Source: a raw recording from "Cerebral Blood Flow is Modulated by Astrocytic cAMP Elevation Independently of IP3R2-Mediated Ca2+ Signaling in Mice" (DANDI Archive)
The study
Astrocytes wrap the brain's blood vessels. The authors ask whether raising astrocyte cAMP changes vessel diameter, and whether this needs calcium release through the IP3 receptor type 2 (IP3R2). Mouse cortical astrocytes express bPAC, a bacterial enzyme that makes cAMP under blue light, delivered by AAV.

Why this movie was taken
It is one of many recordings, not chosen for what it shows, made to compare IP3R2 wild-type and knockout mice. This is an awake wild-type female, 15 weeks old, with bPAC in astrocytes. Somatosensory cortex is seen from above with a one-photon macroscope. Albumin-mScarlet labels blood plasma, so surface vessels are bright; astrocytes, cAMP and calcium are not shown. Left: fluorescence. Right: smoothed change from the first 14 s (grey none, white brighter, black dimmer; ±5%). Bright lines along both walls mean widening, dark lines narrowing, one of each movement. Blue light is on at 14.2-15.2 s; its leak into the camera can dim all vessels. The clip covers 0-89.4 s of a longer recording, 0.6 s per frame, three raw frames averaged. Small sideways shifts were corrected and broad brightness changes divided out; slow, even brightening may reflect background bleaching. Scale not recorded.

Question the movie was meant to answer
Does the width of surface vessels change after the blue-light pulse and, if so, in which vessels, in which direction and when?

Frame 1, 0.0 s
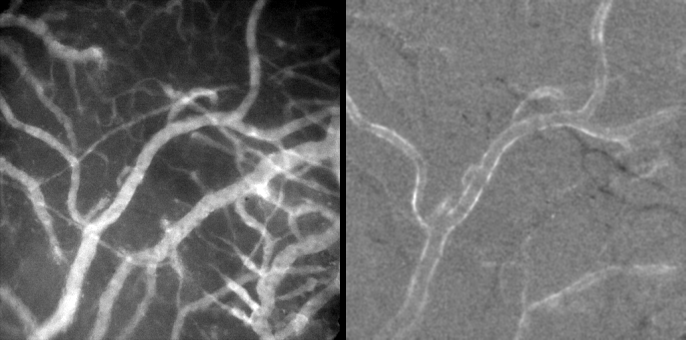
Pial vessels lie over the somatosensory cortex: arteries, whose smooth muscle sets their calibre, bring blood to the arterioles that dive into the tissue, and thin-walled veins drain it. Astrocyte endfeet wrap the penetrating arterioles and the capillaries, and also form the limiting layer beneath the surface vessels. Blue light will make bPAC raise cAMP in these astrocytes, testing whether they can signal smooth muscle to relax or contract. Comparison with knockout mice asks whether IP3R2 is needed; this wild-type animal alone cannot answer that.

No light has been given yet, but vessel tone is already fluctuating. The large branching trunk with its thick stem, the thinner left and upper arms and the side branch carry bright lines on both walls, so they are wider now than their average over the first 14 s: about 9% in the left arm and 5-6% in trunk and stem. A slender vessel near the lower right is about 5% wider too. The equally large neighbouring trunk is only about 1% wider, so I would guess that the reactive tree is arterial and the quiet trunk venous. If so, the thick stem is upstream and the thinner arms are its downstream branches. Faint dark streaks where vessels cross are too patchy to read as narrowing.

In awake mice, such swings commonly come from vasomotion, arousal or movement. The baseline is therefore not flat, and any light response must stand out from this spontaneous dilation.

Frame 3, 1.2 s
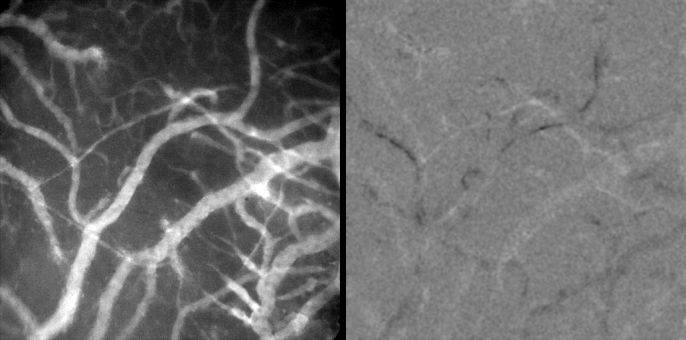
The presumed arterial tree gives up its spontaneous dilation well before any light, probably as its smooth muscle regains tone. The bright lines along both walls of the main trunk and its two arms weaken slightly by 0.6 s, then almost vanish by 1.2 s, returning these vessels to about their average baseline width. The slender lower-right vessel loses its brightness too, so it may share the same control.

Some segments now have a dark line along mainly one wall, as on the left arm and the upper bend, while a thin crossing vessel brightens. That mix suggests a small brain movement or focus change along with the tone change, and it may exaggerate how abrupt the last step looks. I would not call it constriction below baseline.

The neighbouring trunk shows only faint brightening, without paired wall lines, which still fits a vein. Arterial width can therefore swing within about a second without bPAC activation.

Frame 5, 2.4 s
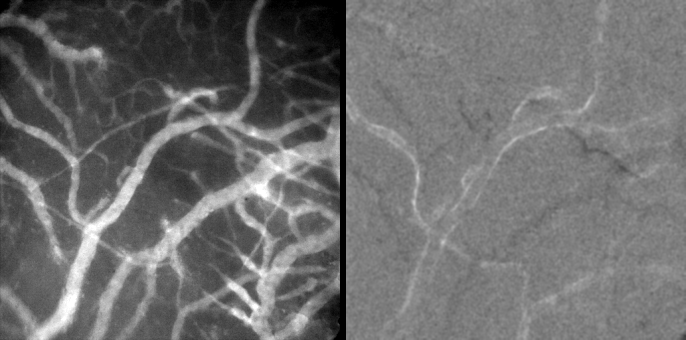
The presumed arterial tree widens again, still long before the light. At 1.8 s the upper bend and left arm keep dark lines along mainly one wall; one step later, bright lines run along both walls of much of the trunk and part of the left arm, which is now about 5% wider than its baseline average. The side branch and the slender lower-right vessel brighten with them. This shared behaviour strengthens the idea that they form one arterial network, while the neighbouring trunk stays within about 1% of its own average and without paired wall lines, as expected for a vein.

Wide, narrower, then wide again within 2.4 s is fast for vasomotion, which in awake mouse cortex spans about 0.05-0.25 Hz and is strongest in arterial walls and weakest in veins [PMC12361817]. Brief arousal-related changes in smooth muscle tone are another candidate. Heartbeat pulsation is a poor one, because each frame averages 0.6 s, several beats. Breathing or a focus change would be expected to disturb the vein as well. The thin vessel leaving the bend flips from bright to dark as the tree brightens, which does suggest some change in focus, plasma content or flow there.

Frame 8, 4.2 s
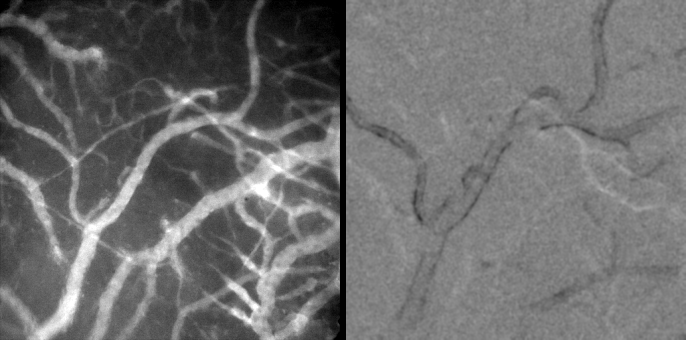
The presumed arterial tree narrows below its baseline average for the first clear time, still ten seconds before the light. It was widest at 3.0 s, with bright lines on both walls of the trunk and left arm, passed through baseline at 3.6 s, and by 4.2 s has dark lines along both walls of the left arm, upper arm and much of the trunk. The left arm goes from about 8% above to 5% below its average in 1.2 s, and its lumen also dims, as expected if the plasma column becomes thinner. The side branch and slender lower-right vessel darken too, while the presumed vein keeps its width within 1% and shows no paired wall lines.

A sideways shift would brighten one wall and darken the other, so this is real narrowing, although a thin crossing vessel turning bright shows that something else also changes there. Smooth muscle contraction is the likely cause, quick as it is; a breathing or focus artefact should have moved the vein's walls as well. bPAC activation cannot explain it, so any later light effect must exceed swings in both directions.

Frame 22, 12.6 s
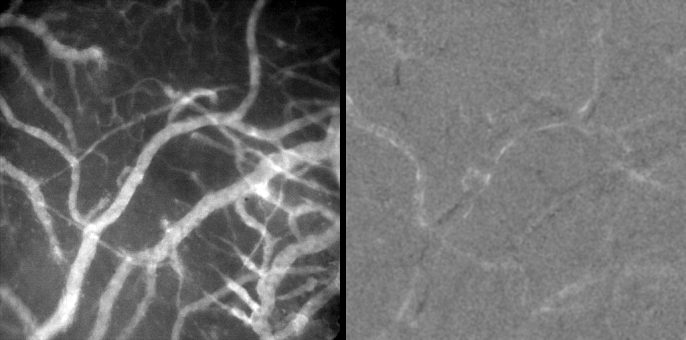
The presumed arterial tree narrows three times before the light, each time briefly, and then starts to widen. The first narrowing lasts from 4.2 to 5.4 s, with dark lines along both walls of the left arm and trunk, about 6% and 3% below average at its deepest, and the slender lower-right vessel dark too; by 6.0 s it has gone. After a faint widening at 7.8 s, paired dark lines return at 8.4 s and deepen at 9.0 s, then vanish by 9.6 s. A third, weaker narrowing crosses the whole tree at 12.0 s. Narrowing held over two or three frames, and absent from the presumed vein, favours smooth muscle contraction.

By 12.6 s the left arm, upper arm and slender vessel brighten, suggesting mild dilation. Much of the trunk is bright on one wall and dark on the other, so it may be slightly displaced. Between the wide state at 3.0 s and this one the tree cycled more than once, so these swings are irregular and faster than 0.1 Hz. The arteries are already widening as the light approaches, so an early dilation could not be credited to astrocyte cAMP alone.

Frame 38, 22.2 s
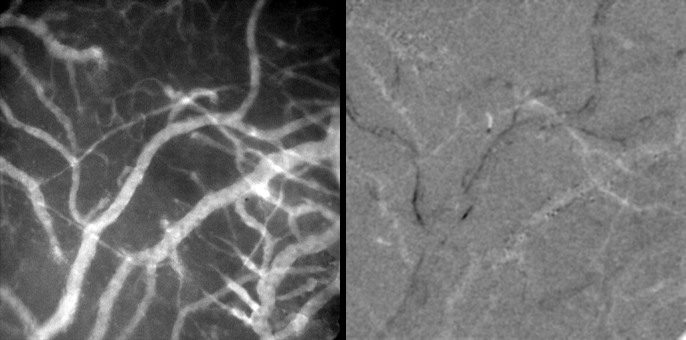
The presumed arterial tree dilates spontaneously just before the light and shows no sustained change in the first seven seconds after it. At 13.2 s bright lines run along both walls of the tree, the left arm about 7% and the trunk 4% wider than average; by 13.8 s it is back near baseline, so the pulse lands on a falling swing. During the light, at 14.4 s, the dimming fills whole lumens rather than tracing walls, so leaked light may contribute. It is stronger in the arterial tree than in the presumed vein, and the tree is about 1.5% narrower, so slight narrowing may coincide. By 15.0 s its width is normal again, and at 16.2 s patchy dark edges mark another slight narrowing.

After near-baseline width at 17.4 s, bright lines along both walls at 18.6-19.2 s show a brief dilation of trunk, arms and slender lower-right vessel, about the size of the one at 13.2 s. It has faded by 20.4 s, and at 22.2 s dark edges on both arms and parts of the trunk mark a narrowing of 2-4%.

These swings match those before the light, so cAMP need not explain them. The presumed vein's lumen brightens evenly without wall lines: probably background bleaching or altered plasma signal, rather than widening.

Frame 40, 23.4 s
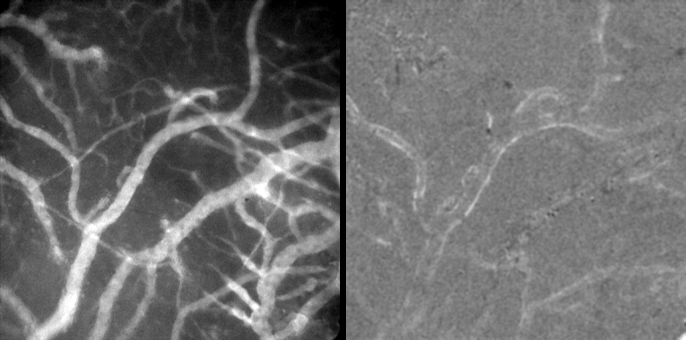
The presumed arterial tree turns from mild narrowing to dilation about eight seconds after the pulse. Its dark edges are only fading at 22.8 s; by 23.4 s bright lines run along both walls of the left arm, and the curved side branch and the short stubs on the trunk are outlined too. The trunk itself brightens mostly along one wall, but no dark line appears opposite, so widening fits better than sideways movement. The slender lower-right vessel joins in, while the presumed vein gains no paired wall lines.

Smooth muscle has probably relaxed along the whole tree, but most of the change takes only 0.6 s, so pressure or movement may contribute. Thin crossing vessels lose their brightness as the arteries widen, a reciprocal pattern seen before the light, perhaps from focus changes.

A delayed cAMP effect is possible, but dilations at 3 and 19.2 s looked similar and faded quickly. Only persistence or further growth would set this one apart.

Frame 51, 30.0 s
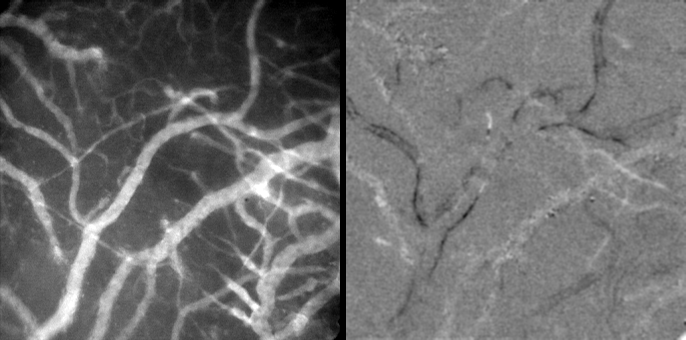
The presumed arterial tree does not keep the dilation that began at 23.4 s, so that one fails the persistence test for a cAMP effect. By 24.6 s its wall lines have gone, and width stays near baseline, with patchy dark edges at 26.4 s. A stronger dilation follows: at 27.6 s the arms and trunk brighten, and at 28.2 s the left arm is about 12% and the trunk 8% wider than before the light, the widest so far, with bright lines on both walls still clear at 28.8 s. By 30.0 s both arms and the slender lower-right vessel have narrowed 5-6% below baseline. The trunk has only returned to baseline and darkens mainly along one wall, so part of that line is local displacement.

The presumed vein keeps its width within 1% throughout, so neither whole-field movement nor focus explains a reversal this fast. Smooth muscle tone, perhaps helped by a change in arterial pressure, is more likely, with the downstream arms narrowing ahead of the trunk. The thin crossing vessels again brighten as the arteries darken. The vein brightens without paired wall lines. Astrocyte cAMP has not produced a steady shift in calibre by 15 s after the pulse, and one larger dilation does not show that it enlarges the swings.

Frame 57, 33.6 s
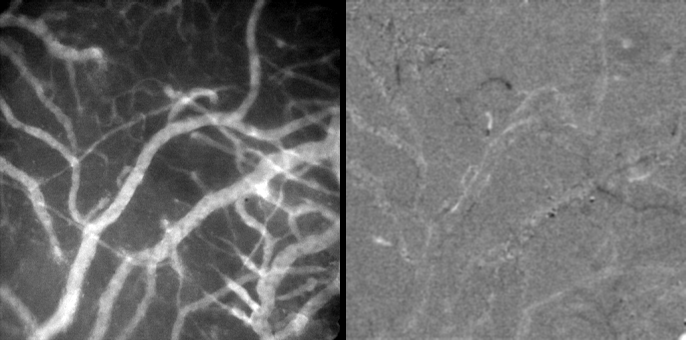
The presumed arterial tree stays narrowed for about another second, then releases and widens mildly, reaching its widest in this interval about 18 s after the pulse. Dark lines hold along both arms and part of the trunk through 31.2 s and are almost gone by 31.8 s. Bright wall lines then build slowly on the trunk and left arm. By 33.6 s they reach the upper bend, with the slender lower-right vessel brightening too. Sustained narrowing favours smooth muscle tone over a passing pulse, though the abrupt release may include movement. The dilation is weaker than at 28.8 s, so there is still no lasting cAMP effect.

Small vessels near the presumed venous trunk, and a larger one at the lower right, brighten or dim across their lumens at different moments. Such vessel-by-vessel changes fit shifting red cell content, since red cells displace labelled plasma, better than the focus changes I suggested earlier for the thin crossing vessels.

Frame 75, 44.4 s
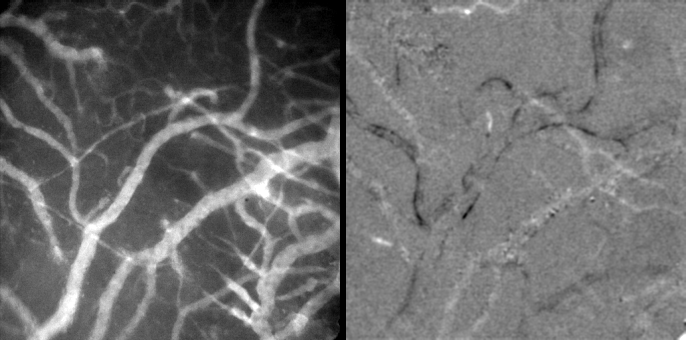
The presumed arterial tree swings through two dilations and three narrowings, ending about 29 s after the pulse in one of its more extensive narrowings so far. Bright lines on both walls of the left arm, trunk and stem mark the first dilation, which peaks at 36.6 s with the left arm about 12% and the trunk 7% wider; by 37.2 s the upper arm is already back at baseline. Both arms are narrow at 37.8-38.4 s. At 39.0-39.6 s the left arm recovers to slightly wide while the right branch stays narrow and the trunk begins to narrow, and at 40.2 s the whole tree narrows again. Branches of one artery that part for about a second point to segmental smooth muscle tone over one shared pressure pulse.

The tree widens together to 43.2 s, then narrows by 44.4 s, with paired dark lines on both arms. The spread of widths is like that before the light, so these alternations give neither a steady cAMP effect nor clearly larger swings.

One wall of the trunk above the branch point keeps a dark patch through most swings, perhaps local displacement or a red cell stream. A thin vessel beyond the bend is bright while the arteries are wide at 42.6 s, weakening the reciprocal pattern. The presumed vein and its tributaries brighten without clear paired wall lines.

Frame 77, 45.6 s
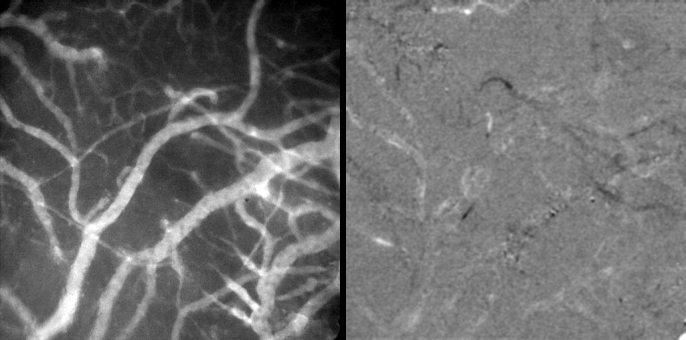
The presumed arterial tree releases its narrowing and is back near baseline width by 45.6 s, about 30 s after the pulse ended. At 45.0 s the dark lines are weaker on both arms, but one continuous line remains along a wall of the upper bend and right branch. By 45.6 s most have gone, and the left arm and slender lower-right vessel are slightly bright, so mild widening may be starting. Smooth muscle probably relaxes, though the quick last step leaves room for pressure or movement. This narrowing does not persist as a steady cAMP effect either.

Thin vessels crossing near the presumed venous trunk stay bright through 45.0 s, then dim together as the arteries recover. That shared flip revives the reciprocal pattern and makes my vessel-by-vessel red cell explanation less sufficient; a focus or flow change common to them is equally plausible. The presumed vein's lumen also loses its brightness without paired wall lines, which bleaching alone would not explain.

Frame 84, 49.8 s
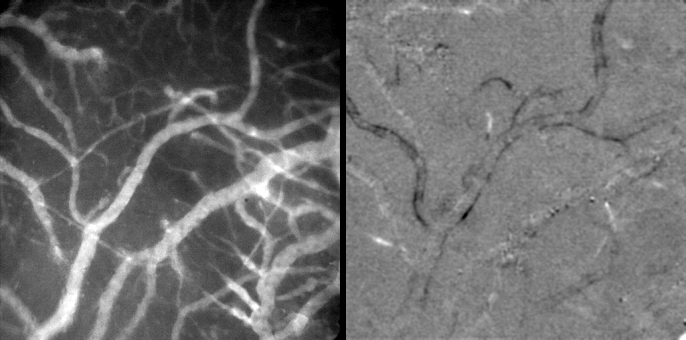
The presumed arterial tree makes one of its strongest dilations so far, about 33 s after the pulse, then reverses within two seconds. The mild widening I suspected at 45.6 s does not build; the tree stays near baseline through 46.8 s. By 48.0 s bright lines run along both walls of the trunk and stem, and both arms, the right branch and slender lower-right vessel brighten, the left arm reaching about 9% and the trunk 7% above baseline. The dilation halves by 48.6 s. Both arms are narrowing by 49.2 s while the trunk is near baseline, and by 49.8 s paired dark lines mark the arms, with a weaker, one-sided change on the trunk.

The arms leading the trunk fits segmental smooth muscle contraction that starts in the smaller branches, although pressure may add to its speed. Wide states at 36.6, 43.2 and 48.0 s are about five to seven seconds apart, near the upper end of the 0.05-0.25 Hz vasomotion range [PMC12361817], suggesting repeated oscillation rather than a sustained cAMP effect.

The trunk's dark patch shrinks when the artery is widest, favouring local wall displacement over a red cell stream. The presumed vein brightens faintly as the arteries narrow, without clear paired wall lines.

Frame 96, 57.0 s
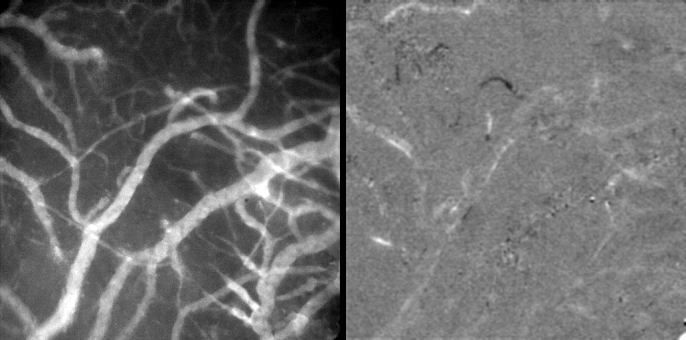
The presumed arterial tree releases its narrowing by 51.0 s, stays near baseline for about three seconds, narrows once more around 55 s, then starts a mild dilation about 42 s after the pulse. From 51.6 to 54.6 s only a thin dark line remains, mainly along one wall of the left arm. At 55.2 s dark lines appear on both walls of parts of the left arm, trunk and stem, with the left arm about 5% and the trunk 3% below baseline, so this is renewed tone rather than displacement. By 57.0 s the left arm, trunk and stem brighten unevenly, the upper arm barely, and the trunk's dark patch fades again as its artery widens. Smooth muscle has probably relaxed in some segments more than others.

No dilation is seen near 53-54 s, so the oscillation of five to seven seconds was irregular or short-lived. A sustained cAMP effect is still not evident.

One curved small vessel stays dim and a short segment nearby stays bright throughout. Because they largely ignore arterial width, slow shifts in red cell content or flow are more likely there than focus changes. The presumed vein keeps its width and shows no paired wall lines.

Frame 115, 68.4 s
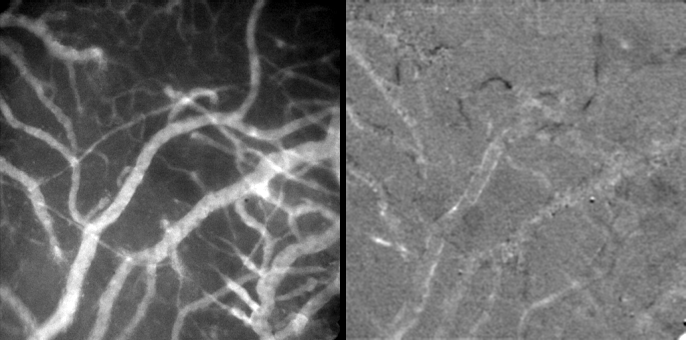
The presumed arterial tree dilates twice in this interval, at 57.6 s and more strongly at 67.8 s, about 53 s after the pulse. The first widening is modest, about 6% in left arm and trunk, and gone from the arms by 58.2 s. Paired dark lines then mark the left arm at 58.8 s, and by 60.6 s dark edges also run along the upper bend, a narrowing of about 4% in that arm. Width stays near baseline from 61.8 to 64.8 s. Mild widening begins at 65.4 s, and at 67.2-67.8 s bright lines run along both walls of the whole tree, including the slender lower-right vessel, with the left arm about 10% and the trunk 9% wider. By 68.4 s the arms are back near baseline, while the trunk and stem are still about 3% wide with bright walls.

The rise is shared across the network, suggesting a common drive such as arousal or movement, while the arms give up the dilation before the trunk, as at 49.2 s. That favours smooth muscle regaining tone first in the smaller branches. A lasting cAMP effect remains absent.

The short bright segment I called lasting fades by 66.6 s, so its red cell or flow change was temporary; the curved vessel stays dim. The presumed vein brightens without paired wall lines.

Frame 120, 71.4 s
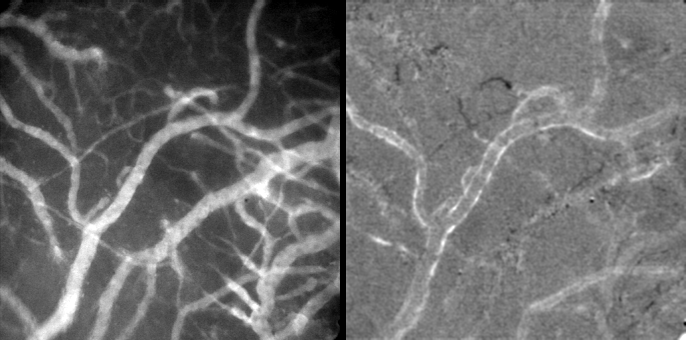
The presumed arterial tree narrows briefly, then dilates along its whole length, reaching one of its widest states about 56 s after the pulse. At 69.0 s dark lines mark the left arm, upper bend and upper arm while the trunk is only near baseline. They stay mostly one-sided through 70.2 s, so displacement exaggerates the line on the bend, but both arms are 3-5% narrower than baseline. Mild widening begins at 70.8 s. By 71.4 s bright lines follow both walls of the left arm, trunk and stem, and the side branch, upper arm and slender lower-right vessel join, with the left arm about 11% and the trunk 7% wider. Such a shared release suggests a drive common to the network, perhaps arousal or movement, rather than purely segmental tone. Similar dilations reversed quickly, so a late cAMP effect would need this one to last.

Thin vessels near the presumed venous confluence brighten at 69.0 s, the larger lower-right vessel from 69.6 s. That sequence favours shifting red cell content over focus. The presumed vein has patchy edges and a slightly bright lumen, but it neither widens nor moves with the arteries, which argues against whole-field displacement.

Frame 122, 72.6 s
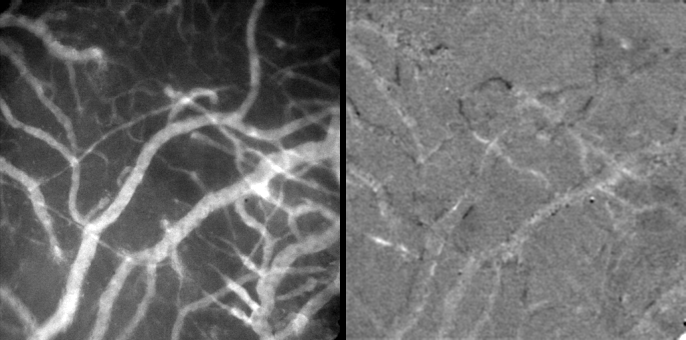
The presumed arterial tree loses its network-wide dilation within about 1.2 s, so this one also fails the persistence test for a late cAMP effect. Bright lines still follow both walls at 72.0 s, already weaker on the arms, but by 72.6 s almost all have gone, including those on the side branch and the slender lower-right vessel. The upper arm keeps a faint dark edge, and the trunk's dark wall patch returns as the artery narrows, again fitting wall position. Smooth muscle probably regains tone across the network, though the abrupt last step leaves room for pressure or movement.

A thin vessel between the trunk and the presumed vein is already brightening at 72.0 s, before most of the arterial narrowing, so its plasma or red cell content may be changing. The presumed vein and its tributaries then brighten across their lumens without clear paired wall lines. That could reflect more labelled plasma after the arterial dilation, but focus or the brightness correction could also produce this reciprocal pattern.

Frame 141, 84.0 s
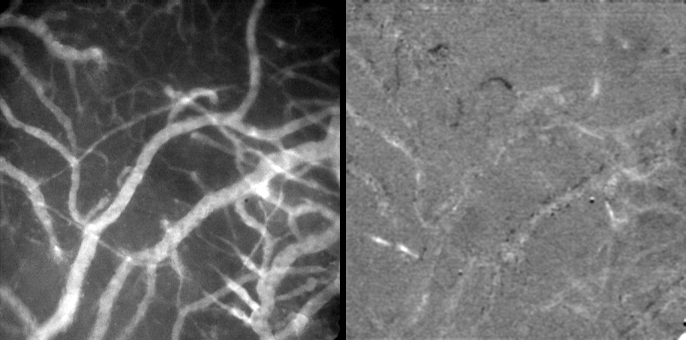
The presumed arterial tree makes two small cycles about a minute after the pulse, then settles near baseline. It narrows first at 73.2-73.8 s, by 4-5% in both arms and less than 2% in the trunk. It then widens briefly at 75.0 s, when bright lines return to the left arm, bend and trunk, about 7% and 3% wider in left arm and trunk, and narrows again at 76.2 s. That second narrowing is shared: paired dark lines stand out on the trunk, but the arms have narrowed by about as much. A last one follows at 78.0 s, and by 78.6 s it has largely reversed. Through 84.0 s the tree stays within about 3% of baseline apart from mild widening of the right branch. Smooth muscle tone thus goes quiet for several seconds, without the lasting calibre shift expected of a late cAMP effect.

Thin vessels at the presumed venous confluence brighten strongly at 76.2 s but much less at 78.0 s when the arteries are just as narrow, so changing plasma or red cell content explains them better than arterial width or focus. A short upper-arm segment brightens from 82.2 s, perhaps for the same reason or through local widening. The presumed vein has a bright lumen with patchy dark edges, not clear narrowing.

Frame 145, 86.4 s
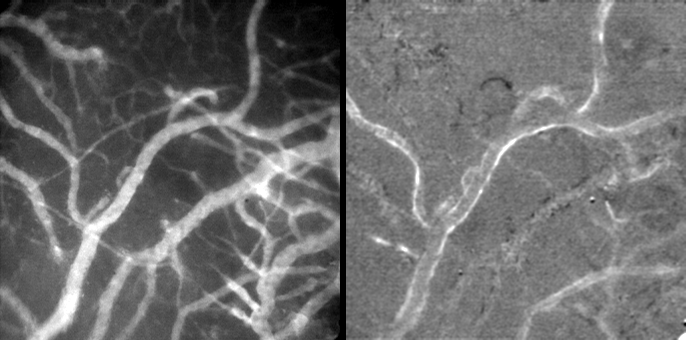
The presumed arterial tree loses its mild widening, then dilates along nearly its whole length, reaching one of its widest states about 71 s after the pulse. By 85.2 s the faint wall lines have gone. At 85.8 s they return almost together on the left arm, upper bend, upper arm and slender lower-right vessel. By 86.4 s they are much stronger, with the stem, right branch, curved side branch and small loop beside the trunk outlined too.

The trunk brightens more on the wall facing the presumed vein, but its opposite wall does not darken, so widening fits better than a sideways shift. The vein keeps almost the same patchy edges, which also argues against whole-field movement. Smooth muscle has probably relaxed under a shared drive, perhaps arousal or locomotion. The stepwise growth over 1.2 s resembles the reversible dilation at 71.4 s, so a late cAMP effect would still need it to last.

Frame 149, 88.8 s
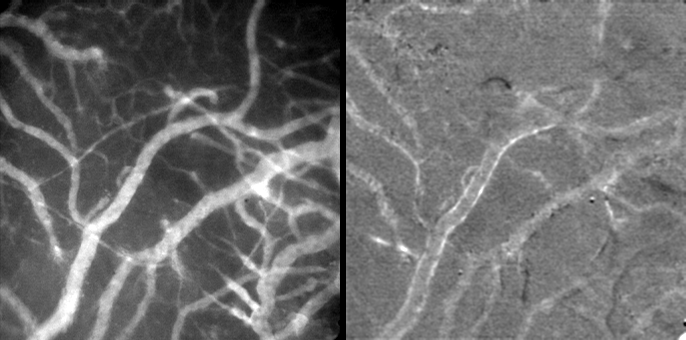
The presumed arterial tree reaches its largest dilation of the whole recording, about 72 s after the pulse, and then loses more than half of it in one step. Paired bright lines strengthen to a peak at 87.6 s, with the left arm about 18%, the upper arm 16%, the trunk 14% and the stem 10% wider than before the light. That is about twice the widest state seen before the pulse and half as large again as any since. The tree stays nearly as wide at 88.2 s. By 88.8 s the slender lower-right vessel is at baseline, while both arms and the right branch are still about 5-6% and the trunk 7% wider. The segments therefore let go almost together, the trunk slightly behind.

In awake mice, sensory stimulation dilates cortical arteries by about 20%, and locomotion also dilates them strongly [PMC7556878], so a bout of movement or arousal could drive a dilation of this size; behaviour is not shown here. A cAMP effect delayed by over a minute cannot be excluded, but a wave that peaks and collapses within three seconds would be an odd form for it.

A short link and curved segment beyond the right branch brighten and fade with the tree, so they are probably arterial too. As the arteries narrow, the presumed vein, its tributaries and vessels beside the left arm brighten without clear paired wall lines, suggesting plasma content, focus or the brightness correction.

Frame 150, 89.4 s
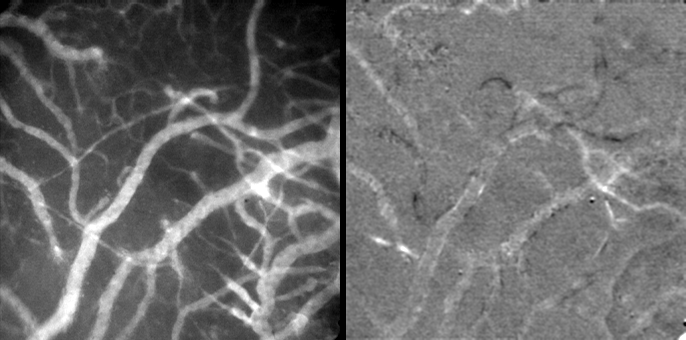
The presumed arterial tree completes its reversal: the trunk loses most of its paired wall lines and is still about 3% wide, while both arms pass about 2% below baseline about 74 s after the pulse. Dark edges mark the upper arm, and the left arm shows a dark patch near its junction; the right branch darkens along one wall but has only returned to baseline width. The trunk following the arms supports smooth muscle in the smaller branches regaining tone slightly sooner. The late dilation, the largest of the clip, therefore lasted only about three seconds and also fails the persistence test.

Thin vessels joining the presumed venous confluence brighten together as the arteries narrow, from plasma content, flow or focus. The presumed vein again shows no paired widening.

Throughout the clip, the arterial tree swings both ways before and after light, without a lasting calibre change. The spread of its widths stayed close to the pre-light level until this last dilation, so there is little sign that cAMP enlarged the swings. This single recording cannot separate one large late event from spontaneous tone, or test IP3R2.

